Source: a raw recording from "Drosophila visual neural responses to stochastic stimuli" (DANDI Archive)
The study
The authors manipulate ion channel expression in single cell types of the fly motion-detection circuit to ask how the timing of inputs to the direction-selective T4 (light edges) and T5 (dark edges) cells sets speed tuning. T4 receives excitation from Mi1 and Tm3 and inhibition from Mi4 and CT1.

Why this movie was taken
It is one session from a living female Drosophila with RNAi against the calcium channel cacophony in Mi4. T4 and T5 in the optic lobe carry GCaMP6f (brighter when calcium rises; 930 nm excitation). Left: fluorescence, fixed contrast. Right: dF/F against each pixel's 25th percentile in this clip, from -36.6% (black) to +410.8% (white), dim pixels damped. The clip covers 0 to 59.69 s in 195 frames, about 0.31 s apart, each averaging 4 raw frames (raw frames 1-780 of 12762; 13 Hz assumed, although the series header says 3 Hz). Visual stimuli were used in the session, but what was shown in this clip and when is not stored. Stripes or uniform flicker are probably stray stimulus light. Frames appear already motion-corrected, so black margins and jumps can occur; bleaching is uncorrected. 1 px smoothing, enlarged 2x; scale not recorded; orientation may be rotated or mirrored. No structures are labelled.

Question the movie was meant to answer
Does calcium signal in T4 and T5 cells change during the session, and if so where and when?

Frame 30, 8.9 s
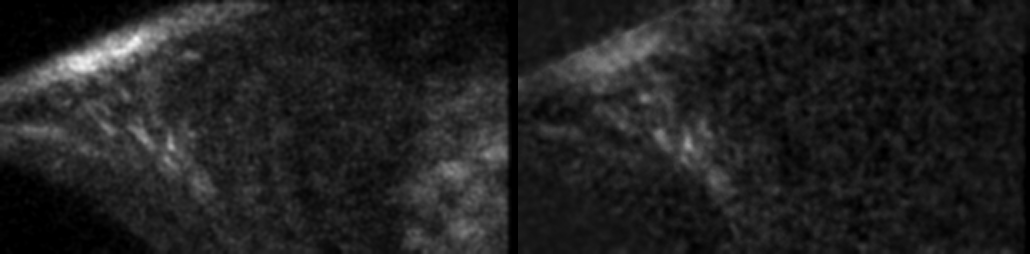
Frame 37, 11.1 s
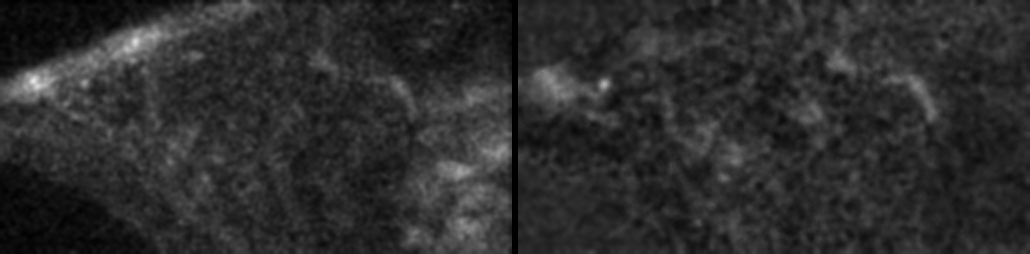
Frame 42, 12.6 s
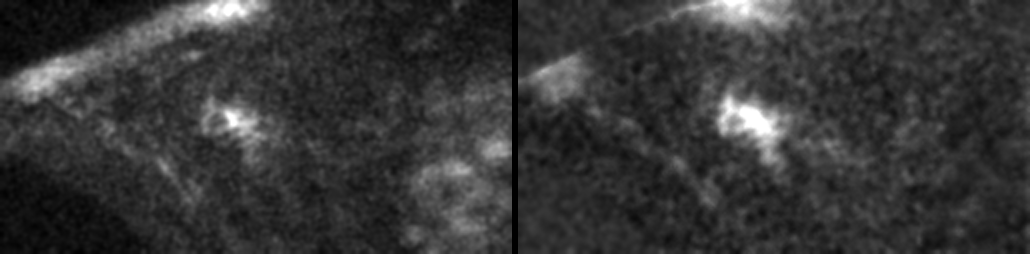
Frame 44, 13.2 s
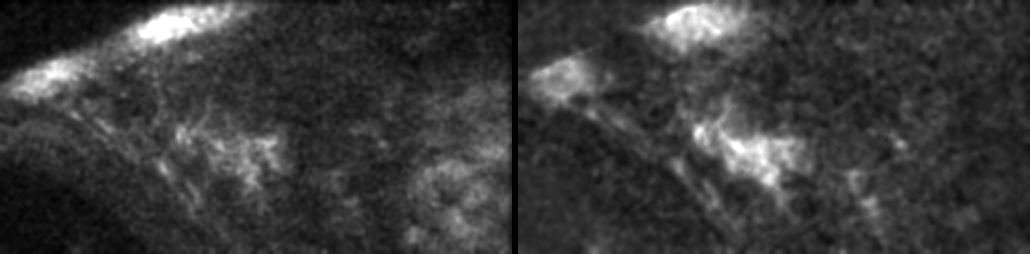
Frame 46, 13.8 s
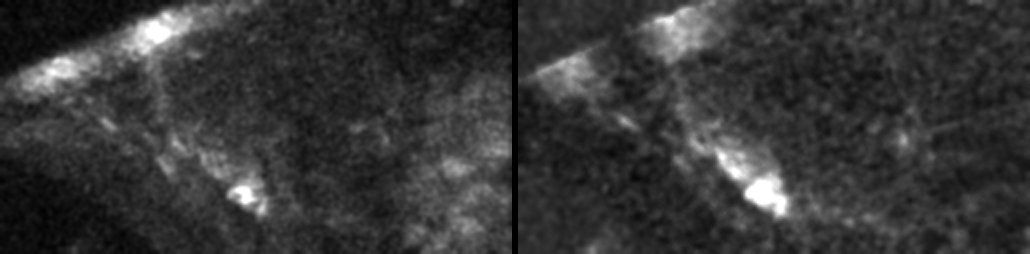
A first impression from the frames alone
All three brightenings open at the same mid-band site, then split both ways, although the terminal sweeps differ. Frames: the band first rises at nearly the same place at 8.3, 32.0 and 56.9 s. Each time the signal then appears both nearer the tip and farther out (by 10.2, 33.8 and 59.1 s). Yet the terminal front runs away from the band at 11.4-14.5 s and toward it at 32.3-35.1 s. Inference: one edge reversing direction should reverse the dendritic order from the start, so a shared, diverging opening is unexplained. It may be a response to the edge appearing, two edges or an expanding pattern, several T4 subtypes overlapping in M10, or weaker direction selectivity after Mi4 knockdown.

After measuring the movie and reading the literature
Opposite moving edges begin at one dendrite site
In one fly, three waves of brightening each started in the same middle stretch of a band of motion-detecting dendrites and spread both ways, while the stronger wave seen in the two complete events reversed between them, so the shared start probably comes from a different group of cells in the same layer.

What cannot be tested comes first: there is no stimulus log, no subtype label and no matched control, so cause and genotype are open. All positive counts are from one fly.

The opening is real in 3 of 3 brightenings. After stray-light subtraction they begin in overlapping mid-band stretches (x 68-120, 90-160, 68-124) and spread both ways. Separate strips across the band agree, no frames repeat, and image shifts stay within 0.5 px. The exact site varies by up to 34 px, and the second bout is broader.

The band brightens with light and the lower-left strip with dark, as T4 in M10 and T5 in the lobula should. Two adjacent lobula-plate columns prefer different sweeps: column A 1.87 against 0.59, column B 0.92 against 1.94, with the dark sweeps following suit. That is the known arrangement of opponent layers.

The first reader missed a second phase. About four seconds into bout 1 a stronger wave runs inward through the outer band (r -0.99); in bout 2 it runs outward (r 0.98). Along the band, bout 1's opening pattern is anticorrelated with its own strong phase (-0.58) but resembles the starts of bouts 2 (0.75) and 3 (0.90). So a different set of dendrites probably opens each event. Mixed T4 subtypes in M10 are the economical cause; this is inferred.

Several results go against a tidy story. In bout 2 the phases merge except near x=106-122, so its outward spread is largely the front of the strong wave, and the tip arm never reverses. Stray light suggests opposite edges, but with a free duration and poor fits in two of four movies; bout 3's ramp is nearer bout 2 in the main movie, although responses make bouts 1 and 3 the closest pair in 4 of 6 movies. A stimulus that opens centrally remains possible.

Genotype: 1 of 1 other movies with such a band, a control, lacks the opening in bout 1 (0.09 against 0.08 quiet, 1.49 later) and sweeps one way. A CT1 control has its own early component in terminals. Blocking another inhibitory cell, C2, raises null responses, but one fly of each kind decides nothing.

Processing: averaging four raw frames (0.31 s) blurs the first site and could merge phases in bout 2, but cannot make a V lasting 2-5 frames; raw fluorescence was used, so the baseline choice cannot either. Prior registration and projection were not controlled by us. The 60 s excerpt cuts off bout 3's strong phase.

The source paper was unreadable. The nearest opened paper, PMC7069908, explains the layout but describes no order along M10.

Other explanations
1. The stimulus itself opens centrally, or has two edges or wraps (about 20%). For: two activations at many sites in bout 1, and in bout 2 both arms run outward at strong amplitude. Against: other4, on what looks like the same schedule, has one-way travel in bout 1. Untested without the log.
2. Null-direction or onset response raised by Mi4 cacophony knockdown (about 12%). For: opening pattern shared by apparently opposite edges (r 0.75), absent from one control band. Against: one fly of each genotype, positions unmatched; an early component in the CT1 control; a global onset would not travel.
3. Section geometry with one subtype and one edge (about 4%). Reversing a single edge should invert the onset order; onset correlations are positive at all four thresholds. This depends on the edges being opposite.
4. Stray light, motion or display artefact (about 3%). The V survives subtraction and holds in separate strips; shifts are within 0.5 px.

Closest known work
Nearest opened: PMC7069908 (passages), a review. Same: four T4 subtypes per column share M10, each ends in its own lobula-plate layer, T4 responds to ON edges, and Mi4 input lies on the null side. Differs: no spatial order of population signal along M10.
- PMC8769539 (opened, passages): T4/T5 terminals with ON and OFF edges; adjacent opponent layers; tuning varies with retinotopic position. Differs: terminals only.
- PMC13211874 (opened, passages): blocking C2 raises T4 null-direction and full-field flash responses; cites suggested null suppression from Mi4. Differs: other cell, no diverging front.
- PMC4978522 (opened, passages): preferred enhancement and null suppression in single T4 cells. Differs: no population front.
- PMC12488493 (opened, passages): maps M10 columns to viewing directions and finds non-uniform sampling. Differs: anatomy and electrophysiology.
- PMC5047565 (opened, passages): terminal maps for cardinal and diagonal motion.
- PMC5582866 (not opened; abstract): all four subtypes use enhancement and suppression.
Left as new: only the descriptive point that, in one fly, M10 opened at a shared stretch before reversing outer-arm waves.

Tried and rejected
Stray light as the cause: V persists after subtraction. Motion and repeated frames: shifts within 0.5 px, no duplicates. Dependence on one strip of the band: rejected. Single subtype with one edge: disfavoured by positive onset correlations. Discarded measures: 25% threshold in bout 1; three null windows overlapping real events; stray-light traces of other4 and other5, contaminated by responses and jumps. My first draft said the strong dendritic wave follows bout 1 by three seconds; it is about four (frame 27.7 to 41.4).

